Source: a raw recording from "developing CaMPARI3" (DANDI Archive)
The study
CaMPARI is a fluorescent calcium sensor that violet light converts permanently from green to red while calcium is high. Its fluorescence also dims reversibly on binding calcium, the opposite sign to GCaMP. To develop CaMPARI3, the authors expressed CaMPARI1 and candidate variants in mice with viral vectors and compared them by two-photon imaging of living visual cortex.

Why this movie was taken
It is one of many recordings in that comparison. Mouse phpV10-4 (P60, sex not recorded) carries CaMPARI1 variant 10, from retro-orbital injection of a PHP.N-capsid virus. Imaging is at 950 nm, 200 µm deep by the recording's name, during visual stimulation of unstored type and timing. Left: fluorescence; active neurons should darken. Right: same area, fall below each pixel's 85th percentile in this clip, in noise units (1 black, 10 white), so dimming is white. The clip runs 0 to 59.6 s (150 frames, each averaging 12 raw frames); scale not recorded. It is a 172x172 px crop of a 512x512 field; crop and excerpt were placed using the authors' traces, so not a random sample. Both panels are smoothed in time and space. Motion and bleaching are uncorrected; faint flickering mottle is noise, and movement, bleaching, stray light or vessel shadows can also show.

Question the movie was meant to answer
Does this variant's fluorescence change in visual cortex during visual stimulation, and if so where and when?

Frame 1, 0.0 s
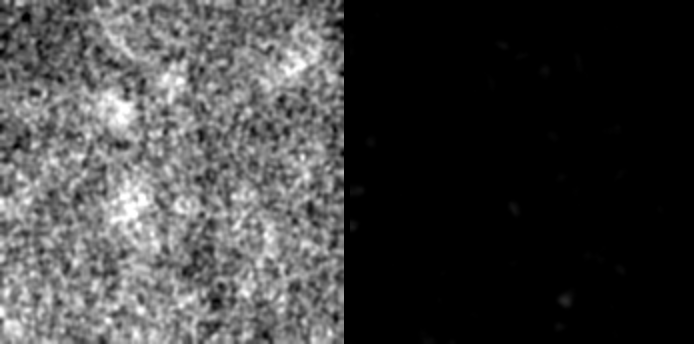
The tissue is living mouse visual cortex about 200 µm down, probably upper layer 2/3, where excitatory cells and interneurons sit in a mesh of dendrites and axons. The virus, delivered through the blood, has made cells express CaMPARI1 variant 10, a fluorescent protein coupled to calmodulin and a calmodulin-binding peptide. When a neuron fires, voltage-gated channels admit calcium; calcium-loaded calmodulin grips the peptide and dims the fluorophore, and brightness returns as pumps and exchangers clear the calcium. In mouse visual cortex generally, a given stimulus drives only a subset of neurons, so the test is whether individual cells darken and recover here.

At the start, several bright, blurred patches, probably sensor-filled somata, stand out from dimmer, grainy neuropil. Their brightness combines expression level with calcium state, so it does not by itself mark active cells. The dimming map is almost black, and the few faint specks are small and weak enough to be noise. This does not show that the cells are quiet: each point is compared with its own high level across the whole clip, so if the sensor bleaches, the opening frames lie above that level and a modest early dip would not register.

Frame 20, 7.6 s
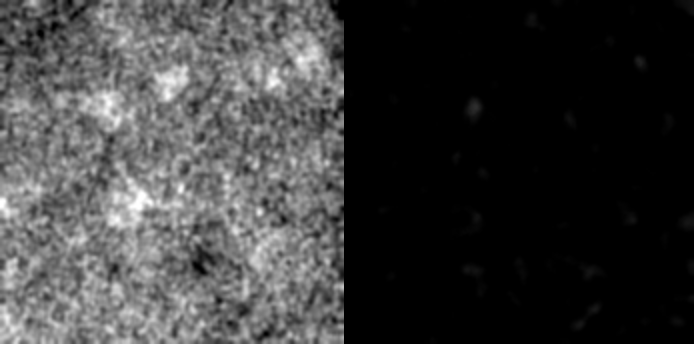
The labelled cells show no dimming and recovery of their own, but the tissue as a whole brightens slightly partway through. Fluorescence drops in the first second, stays low to about 3.6 s, then rises about 0.5% around 4 s and holds until about 7 s, when it starts to slip again. The dimming map misses this because the early tissue is still above its reference level. A fall of calcium shared by many cells would brighten the tissue, but so would a change in background light, and one step cannot tell them apart.

The four or so brightest probable somata stay bright throughout, and the map shows only faint specks that change place. The clearest now lies on one flank of an upper soma, but it is new in this frame, and slight movement or noise explains it as well as calcium does.

A small patch below the largest soma stays dark without registering as dimming. It is probably a standing gap in sensor, such as a capillary or an unlabelled cell, rather than an active neuron.

The level after 4 s is close to that at the start, so bleaching is not yet evident.

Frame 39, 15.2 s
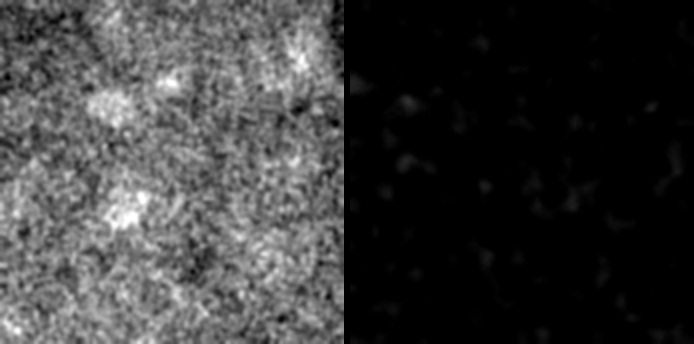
The whole tissue dims by about 1% for some 4 s and then recovers, with no labelled neuron standing out. Fluorescence falls from 8 to 8.8 s, stays low to about 11.6 s and is back near its earlier level by 12.4 s. In the map this appears as weak scattered fragments, but the fall is not confined to neuropil: the largest soma and its upper neighbours fall as well, while still looking bright against their surroundings. A brief calcium rise shared by many cells and processes would do this; so would less background light, a small depth shift or more blood overhead. I would not yet call it a visual response.

The speck flanking the upper soma was gone about a second later while that cell stayed bright, which favours noise or movement over calcium.

The largest soma sometimes looks like a bright rim around a dimmer centre, clearest at 14 s. CaMPARI sensors are commonly kept out of the nucleus, so this is probably cytoplasm around a nucleus. The rim comes and goes, probably from noise or slight focal movement, and the map shows no dimming there.

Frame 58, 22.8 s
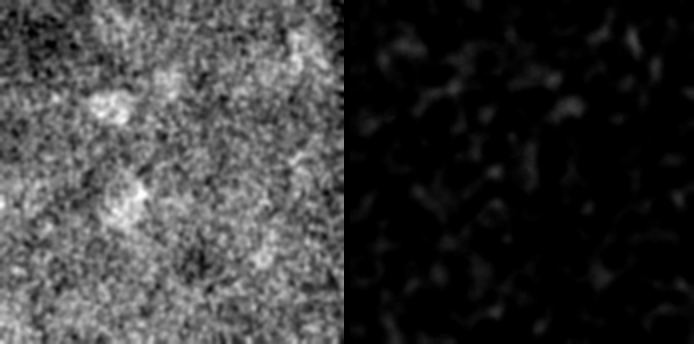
The tissue goes through a second shared dimming, slightly deeper than the first, while no labelled soma gives a calcium response of its own. Fluorescence falls sharply around 16.0 s, stays about 1.2% low from 16.8 to 20 s, and rises again around 20.4 s to a plateau that lasts to the end of the interval. The map shows this as fragments that change shape between frames. They look like neuropil because neuropil fills most of the field, but the largest soma and its brightest neighbour fall at least as much. The smaller upper soma looks fainter at the end, but its brightness has flickered throughout.

Synchronous input to many dendrites and axons could raise calcium across the tissue. A change in background light, a depth shift, or more blood overhead could also dim somata and neuropil together. The onset follows the previous one by about 8 s and the low phase again lasts about 4 s, so the event is repeating with a similar shape.

The dark gap below the largest soma persists and at times looks elongated, most clearly at 20.4 s. A capillary moving in and out of focus is possible, though noise could also alter its outline.

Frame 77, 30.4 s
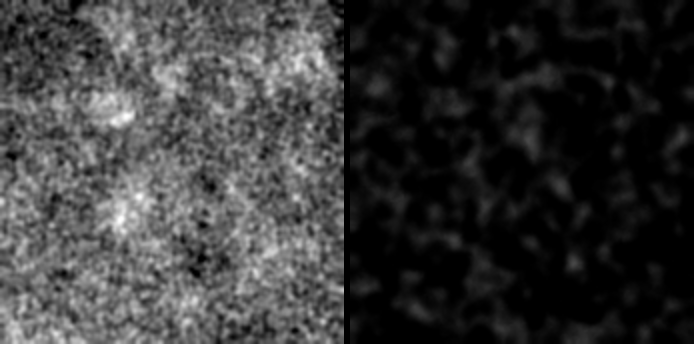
The tissue dims a third time, and the timing is becoming regular. Falls have come at about 8.4, 16.0 and 24.4 s, with recoveries near 4, 12, 20.4 and 28 s, so roughly 4 s low alternates with 4 s high. That resembles a timed stimulus: a published CaMPARI experiment showed mice gratings for 4 s followed by 4 or 8 s of grey (PMC9871923). The timing here is not stored, so this is an inference. Cortical vasomotion is also slow, commonly near 0.1 Hz, but usually less regular than this.

This time the tissue is lowest around 26.4 s and returns gradually, reaching its plateau by 29.2 s; the weak map signal left at 30.4 s belongs to that plateau. Each plateau is lower than the one before. At 24.0 s only about half of the second fall had been regained, so a slow fade, probably bleaching, runs beneath the reversible dimming.

The main somata remain recognisable. A weak patch beside the largest one at 28.0 s has gone by 29.2 s, so it is not a convincing somatic transient. Light from the display reaching the detector could follow a stimulus as faithfully as calcium, so regular timing alone does not prove a neural response.

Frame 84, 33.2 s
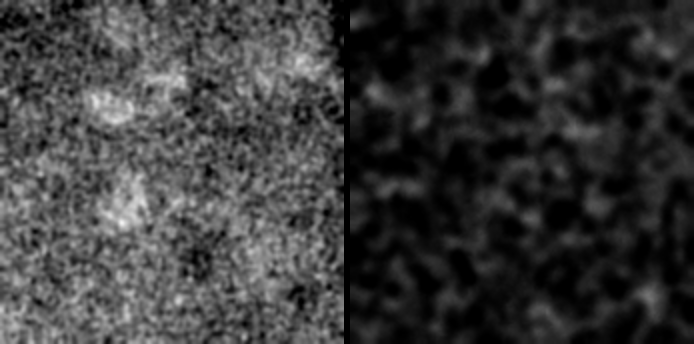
The cortex enters a fourth shared dimming, again on time. Fluorescence holds its plateau to about 31.6 s, falls around 32.8 s, some 8 s after the last drop, and is about 1% lower by 33.2 s, still with no labelled soma giving a calcium transient of its own. Four evenly spaced onsets favour something timed by the experiment over free-running vasomotion.

The fall comes at once across the field, and it is not a neuropil signal alone: over the completed cycles the largest soma and its bright neighbour have dimmed by about as much as the tissue as a whole. The cells look clear in the map because the surrounding mesh is mostly noise lifted by the shared fall.

Visually driven neuropil calcium is a fair candidate in general. In mouse V1, neuropil responds to gratings more reliably than neighbouring somata and is coherent over at least 200 µm (PMC5519560). Background light from the display would be just as regular and even more uniform, so the spatial pattern matters more than the timing.

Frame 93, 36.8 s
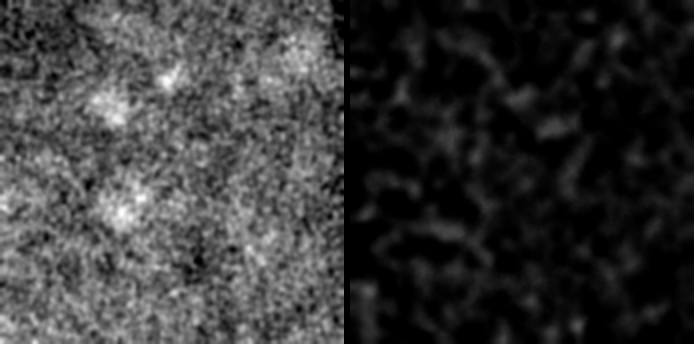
The cortex recovers from its fourth shared dimming, and again no labelled soma shows a convincing calcium transient. Fluorescence is lowest around 33.6 to 34.4 s, creeps up, then steps back to a plateau between 36.0 and 36.8 s, giving the same 4 s low phase as before. The gradual part could be calcium clearance and slow sensor unbinding, or relaxing vessels, riding on a more switch-like change.

The somata, the neuropil and the dark gap below the largest soma all fell by similar absolute amounts in this cycle. A calcium rise should dim sensor-rich places most, so this evenness favours background light or diffuse haze, though the measurement for one cycle is noisy.

The smaller upper soma changes from a faint, elongated patch to a compact bright one by 35.2 s and stays so, brightening before the tissue as a whole recovers. Falling calcium would do this, but the swing is within what noise gives a patch of this size. A brighter speck in the neuropil flanking the largest soma at 34.4 s fades within about a second, probably noise.

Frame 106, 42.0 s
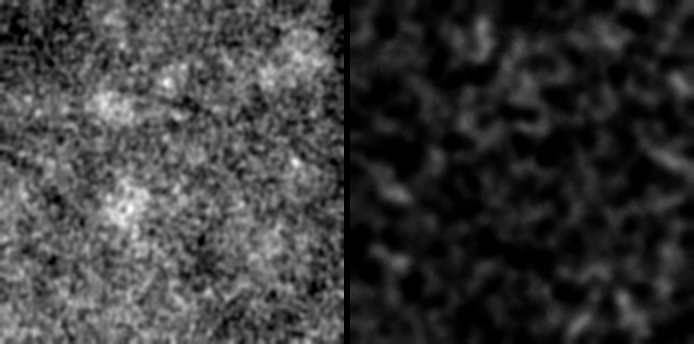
The cortex passes through its bright phase and then begins a fifth shared dimming, again 7.6 to 8 s after the last onset. Fluorescence holds a plateau from 36.8 to about 40 s, falls sharply around 40.4 s and stays low to 42.0 s. Five onsets at nearly equal spacing make a timed cause much likelier than vasomotion or spontaneous activity.

The smaller upper soma is the closest thing to a single-cell candidate. It fades between 38.4 and 40 s, over most of its outline rather than on one flank, and largely returns by about 41.2 s. Calcium in the cytoplasm would dim it this way. However, the dip starts during the bright phase, before the shared fall, and its depth, roughly a quarter of the cell's brightness above its surroundings, is no more than noise produces elsewhere in this field. The largest soma keeps its bright cytoplasm, with a rim around a darker centre clearest at 38.4 s, and shows no convincing cell-wide transient.

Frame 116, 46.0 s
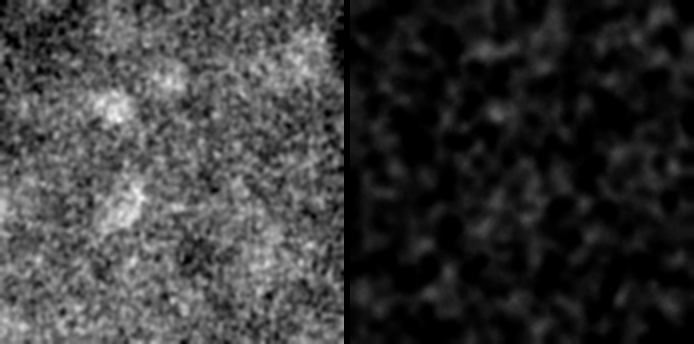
The cortex completes its fifth shared dimming and recovers, still without a convincing somatic calcium transient. Fluorescence drifts down to its lowest around 43.6 s, then steps up between 44.0 and 44.8 s to a plateau that holds to 46.0 s. The low phase again lasts about 4 s. Most of the return takes under a second, close to the limit set by the smoothing. CaMPARI1 is known for slow calcium unbinding (PMC6202339), though variant 10 may differ, so so brisk a recovery somewhat favours an on-off change in light over calcium clearing from the sensor.

The strongest local signal appears at 44.0 s on one flank of the smaller upper soma, with a weaker patch on the other. The cell itself stays bright and narrow between them, and the patches are gone by 44.8 s. A firing neuron should dim across its cytoplasm, so noise or a slight shift fits better, although calcium in adjoining processes is possible. The largest soma keeps its bright cytoplasmic rim throughout.

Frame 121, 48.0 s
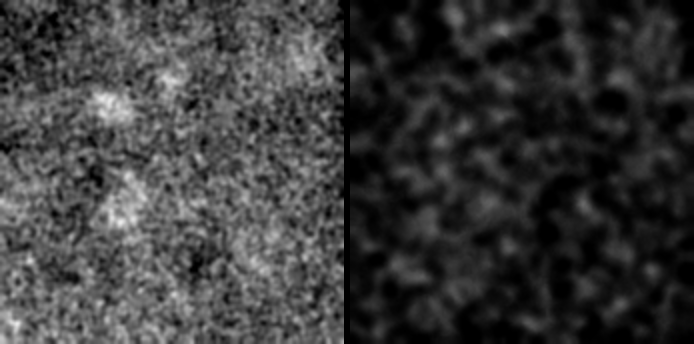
The cortex begins a sixth shared dimming, on schedule. Fluorescence holds its plateau to about 46.8 s, slips slightly, and is falling steeply by 48.0 s, about 7.6 s after the fifth drop. The map fills in step by step over the same interval. The small early slip could be noise or a slow drift and does not break the rhythm: six falls are now spaced by 7.6 to 8.4 s. That suits a strictly timed stimulus cycle better than vasomotion or spontaneous activity, without saying whether neurons or display light carry it.

The largest soma changes from an elongated cell with one bright flank to a rounder, more even patch. Weak dimming lies along that flank from 46.4 to 47.2 s, but it is no stronger than in nearby neuropil and does not cover the cell, so noise or a slight shift fits better than firing. The bright upper soma stays bright.

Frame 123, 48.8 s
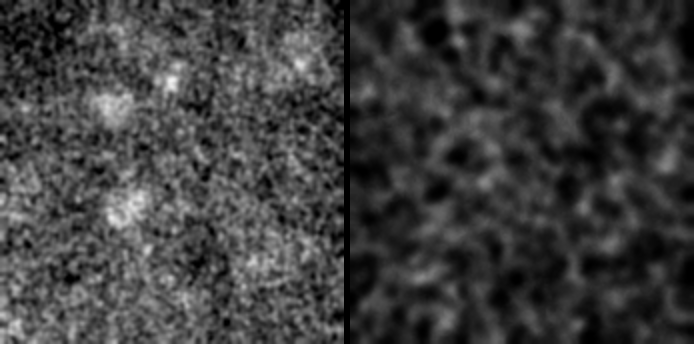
The tissue drops into its sixth shared dimming, about 1.1% below the plateaus before it. Most of the fall happens between 47.6 and 48.8 s, and the map darkening spreads across the field at once. No soma stands out as a calcium-active cell.

The smaller upper soma looks more compact as its surroundings dim, and the largest soma and its bright neighbour stay clear. That clarity is not evidence that cells are spared. Through the earlier cycles, somata have fallen by about as much as the tissue around them, so contrast between cells and neuropil has hardly changed. A calcium rise confined to dendrites and axons should sharpen cells against their surroundings, and one that included somata should mute them. Neither is clear, which suits an even change in background light or haze better. A loop of dimming between the two main somata encloses undimmed neuropil, not a cell, and is no stronger than the mesh around it.

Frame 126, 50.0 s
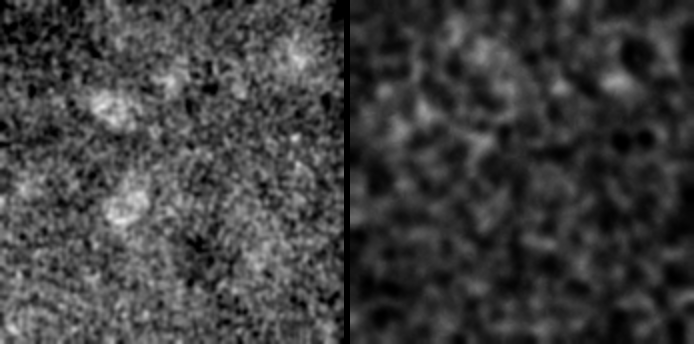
The sixth shared dimming holds steady, and no labelled soma shows a convincing calcium transient. Fluorescence is flat from 48.8 to 50.0 s, so the changing patchiness of the map, with fragments among the upper cells, is mostly noise on a constant shared fall. One patch beside the far upper soma lasts the whole interval and strengthens by 50.0 s. It lies in neuropil next to the cell, which stays bright, so local dendritic or axonal calcium is possible but unproven.

The smaller upper soma, compact until 49.2 s, turns faint and diffuse by 50.0 s, but the map shows no matching cell-wide dimming. Meanwhile, the largest soma resolves into a clear cytoplasmic rim around a darker centre, probably its nucleus, and its bright upper neighbour lengthens, with dimming on its flanks rather than across it. Changes of outline this small are within the image noise, so they need neither calcium nor a change of focus.

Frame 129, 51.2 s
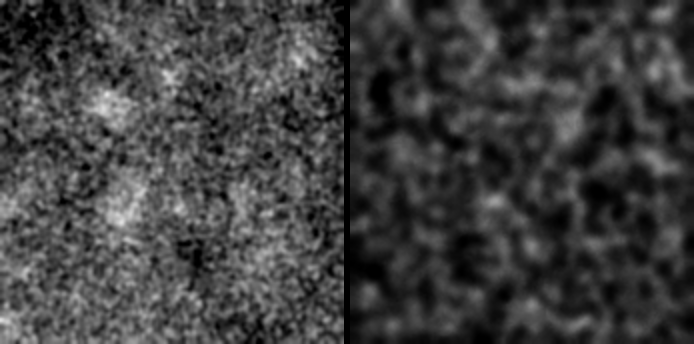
The sixth shared dimming continues at an almost constant level to 51.2 s. Since the steep fall near 48 s it has lasted a little over 3 s, within the usual 4 s low phase. The lasting patch beside the far upper soma broadens at 50.4 s and is gone by 50.8 s, so it gives little support for sustained local calcium.

The smaller upper soma is the cell to watch. It shrinks to a small faint spot and is dimmer against its surroundings at 50.8 and 51.2 s than at 50.0 s. Calcium in its cytoplasm could do this during the same phase in which the whole tissue is low, but a dip of this size also occurs in ordinary neuropil by chance. The largest soma's rim dissolves into a diffuse patch, with weak dimming on one flank from 50.4 s. The opposite side stays bright and the patch is little stronger than the surrounding mesh, so noise or a slight shift explains it better than firing.

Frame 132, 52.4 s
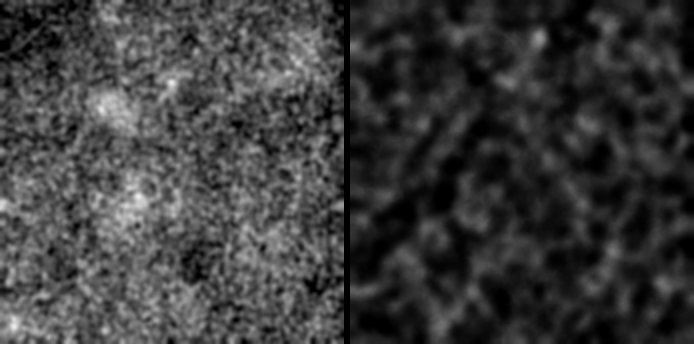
The tissue recovers from its sixth shared dimming, again without a convincing calcium transient in any labelled soma. Fluorescence stays at its lowest to 51.6 s, then climbs, fastest around 52.0 s, so the low phase lasted the same 4 s as before. The recovery is incomplete: the field is still below the plateau it left at 47 s, and the map keeps a raised floor. The reversible part rules out bleaching as the whole cause, while the part not regained is probably accumulated bleaching or drift.

The weak dimming on one flank of the largest soma fades with the mesh, so it was probably part of the shared change rather than that cell firing. A small patch in neuropil beyond the smaller upper soma outlasts the general recovery, with a fainter strip beside the cell. Calcium in a dendrite or axon could do this, but noise or slight movement would suffice. The soma itself remains compact and rather faint.

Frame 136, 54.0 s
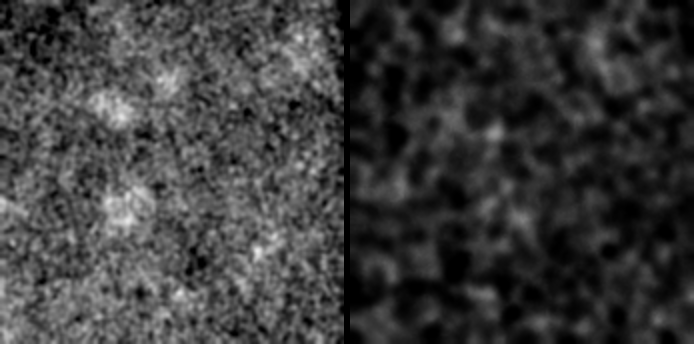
The tissue is in the bright phase that follows its sixth shared dimming. Fluorescence peaks at 52.8 to 53.2 s and changes little to 54.0 s; the slight thickening of the map is noise or slow fading. This plateau is about 1% lower than the last, so some loss is cumulative, as bleaching would give.

A thin strip of weak dimming runs obliquely across the upper flank of the largest soma at 53.2 to 53.6 s. A dendrite carrying calcium could have that shape, but the strip breaks up by 54.0 s, is barely stronger than the mesh, and could be smoothed noise. The soma shows no cell-wide dimming and sharpens into a compact, rim-like patch. A brighter speck in neuropil below the bright upper soma lasts from 53.6 to 54.0 s, too briefly to identify.

The smaller upper soma broadens and regains its usual brightness, and a small bright structure beyond the dark gap emerges at 53.2 s and persists. Falling calcium, slight movement or noise would each explain these.

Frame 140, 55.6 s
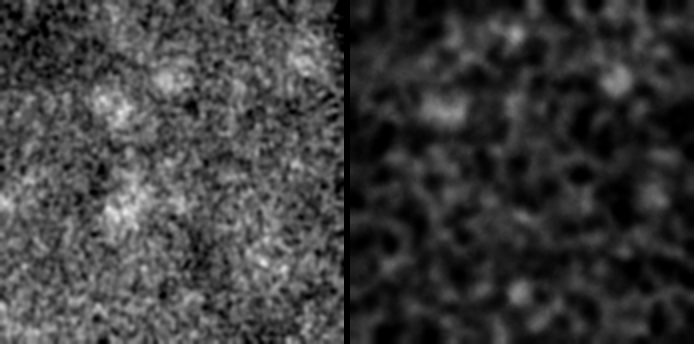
The tissue stays in its bright phase, drifting down only slightly, and the bright upper soma gives the clearest local dimming signal near a main cell. A patch on one flank strengthens from about 54.8 s and by 55.6 s spreads over part of the soma and into adjoining neuropil. Calcium could rise in cytoplasm and a neighbouring process in this way. However, averaged over the whole soma the fall is under a tenth of the cell's brightness above its surroundings, the opposite side stays bright, and the dimming extends beyond the cell. That is a small flank effect, which noise or a slight shift can give, not a cell-wide transient.

The small structure beyond the dark gap drifts slightly, then fades by 55.6 s, leaving local dimming. Its brief appearance suggests movement through focus or noise. Another compact patch forms in neuropil beside the far upper soma, while the smaller upper soma becomes brighter.

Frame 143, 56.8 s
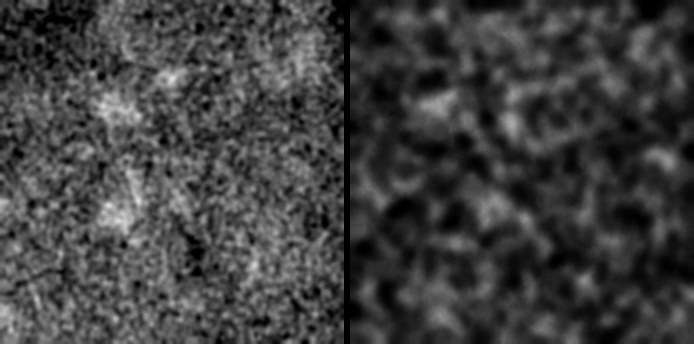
The tissue enters a seventh shared dimming, again about 8 s after the last. Fluorescence begins to fall at 56.0 to 56.4 s and is clearly low by 56.8 s. Seven falls at almost equal intervals make a timed stimulus cycle the best explanation of the rhythm, although the timing itself cannot separate neural calcium from display light.

Several cells change outline over the same step: the largest soma contracts to a lower patch with a thin, process-like extension above it, possibly a proximal dendrite, the smaller upper soma narrows, and the dark gap sharpens. A small displacement of the tissue may contribute, together with noise.

The bright upper soma's flank dimming has lasted about 2 s while most of the cell remains bright, which weakens the case for firing. The far upper soma turns diffuse, with only mesh-level dimming over it, while the patch beside it weakens. A strip near the smaller upper soma strengthens and joins a loop around undimmed neuropil. Dendritic or axonal calcium is possible there, but the loop outlines no visible cell.

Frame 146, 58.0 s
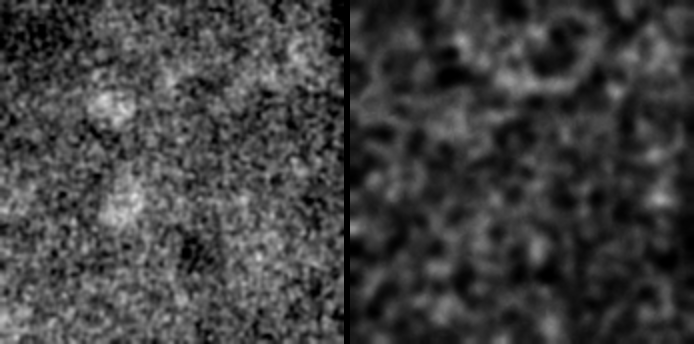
The tissue stays in its seventh shared dimming, and the smaller upper soma dims further than its surroundings. That cell fades between 56.8 and 57.6 s and remains faint at 58.0 s, with dimming over its own position. Calcium-bound sensor would do this. However, the loss is only about a fifth of the cell's brightness above its surroundings, a depth that noise reaches elsewhere in the field, and the dimming continues beyond the cell as an arc around undimmed neuropil. It remains a weak candidate.

The tissue is also displaced sideways slightly more than earlier in the clip. That shift is too small to dim a whole soma this much, but it can alter flanks: the largest soma loses its process-like extension and fills out toward the flank that had been dimmed, and the bright upper soma becomes rounder and reoccupies its dimmed flank, leaving weaker dimming over its lower part. A change in depth could do more, but nothing here measures it. A thin bright process near the tissue edge also disappears by 57.6 s.

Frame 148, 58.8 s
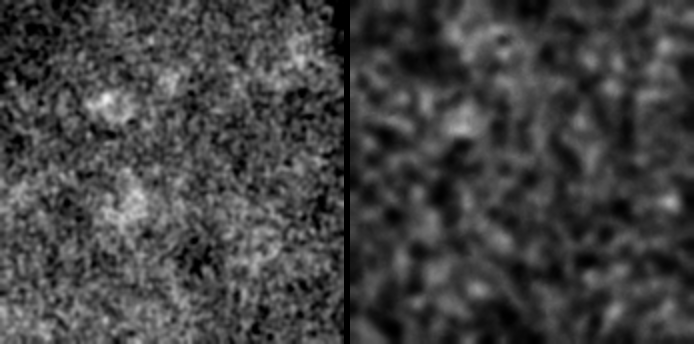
The smaller upper soma brightens again while the tissue remains in its seventh shared dimming. Its dip and return take about 2 s, as a brief calcium rise would, and the arc of dimming across it breaks up. The swing is still within the noise for a cell this small, and the arc extended beyond it, so I would not call it a response.

The bright upper soma shows a stronger patch over its lower part, building from 58.0 to 58.8 s into one of the strongest in the map as the cell's brightness retreats to its upper flank. Calcium binding in the cytoplasm could produce it, but the cell as a whole hardly fades against its surroundings, so brightness has mainly been redistributed. A slight shift or noise explains that at least as well. The largest soma also changes outline again, and a diffuse structure beyond the dark gap brightens; neither is a cell-wide dimming.

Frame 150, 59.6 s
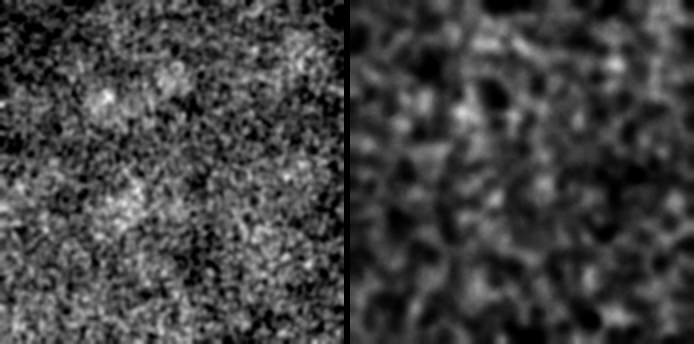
The clip ends in the seventh low phase, with no neuron having given a convincing calcium transient. The bright upper soma's lower part fades further by 59.6 s, leaving a compact bright spot on the upper flank, while the dimming over it narrows instead of spreading across the cell. Calcium confined to part of the cytoplasm is possible, but the cell as a whole has lost only about a tenth of its brightness above its surroundings, within noise.

The smaller upper soma brightens into a rounder body with a hint of a rim, and neuropil between the two upper cells returns to undimmed. The map looks strongest now partly because slow fading has lowered the whole tissue; the last frame is also grainier, probably because smoothing has fewer frames there.

Overall, the tissue dims by about 1% every 8 s, low for 4 s and high for 4 s, and somata, neuropil and the dark gap fall by nearly the same amount. The rhythm fits a timed visual stimulus. The evenness fits added background light, such as light from the display, better than calcium, though a weak shared neuropil response could be hidden within it.

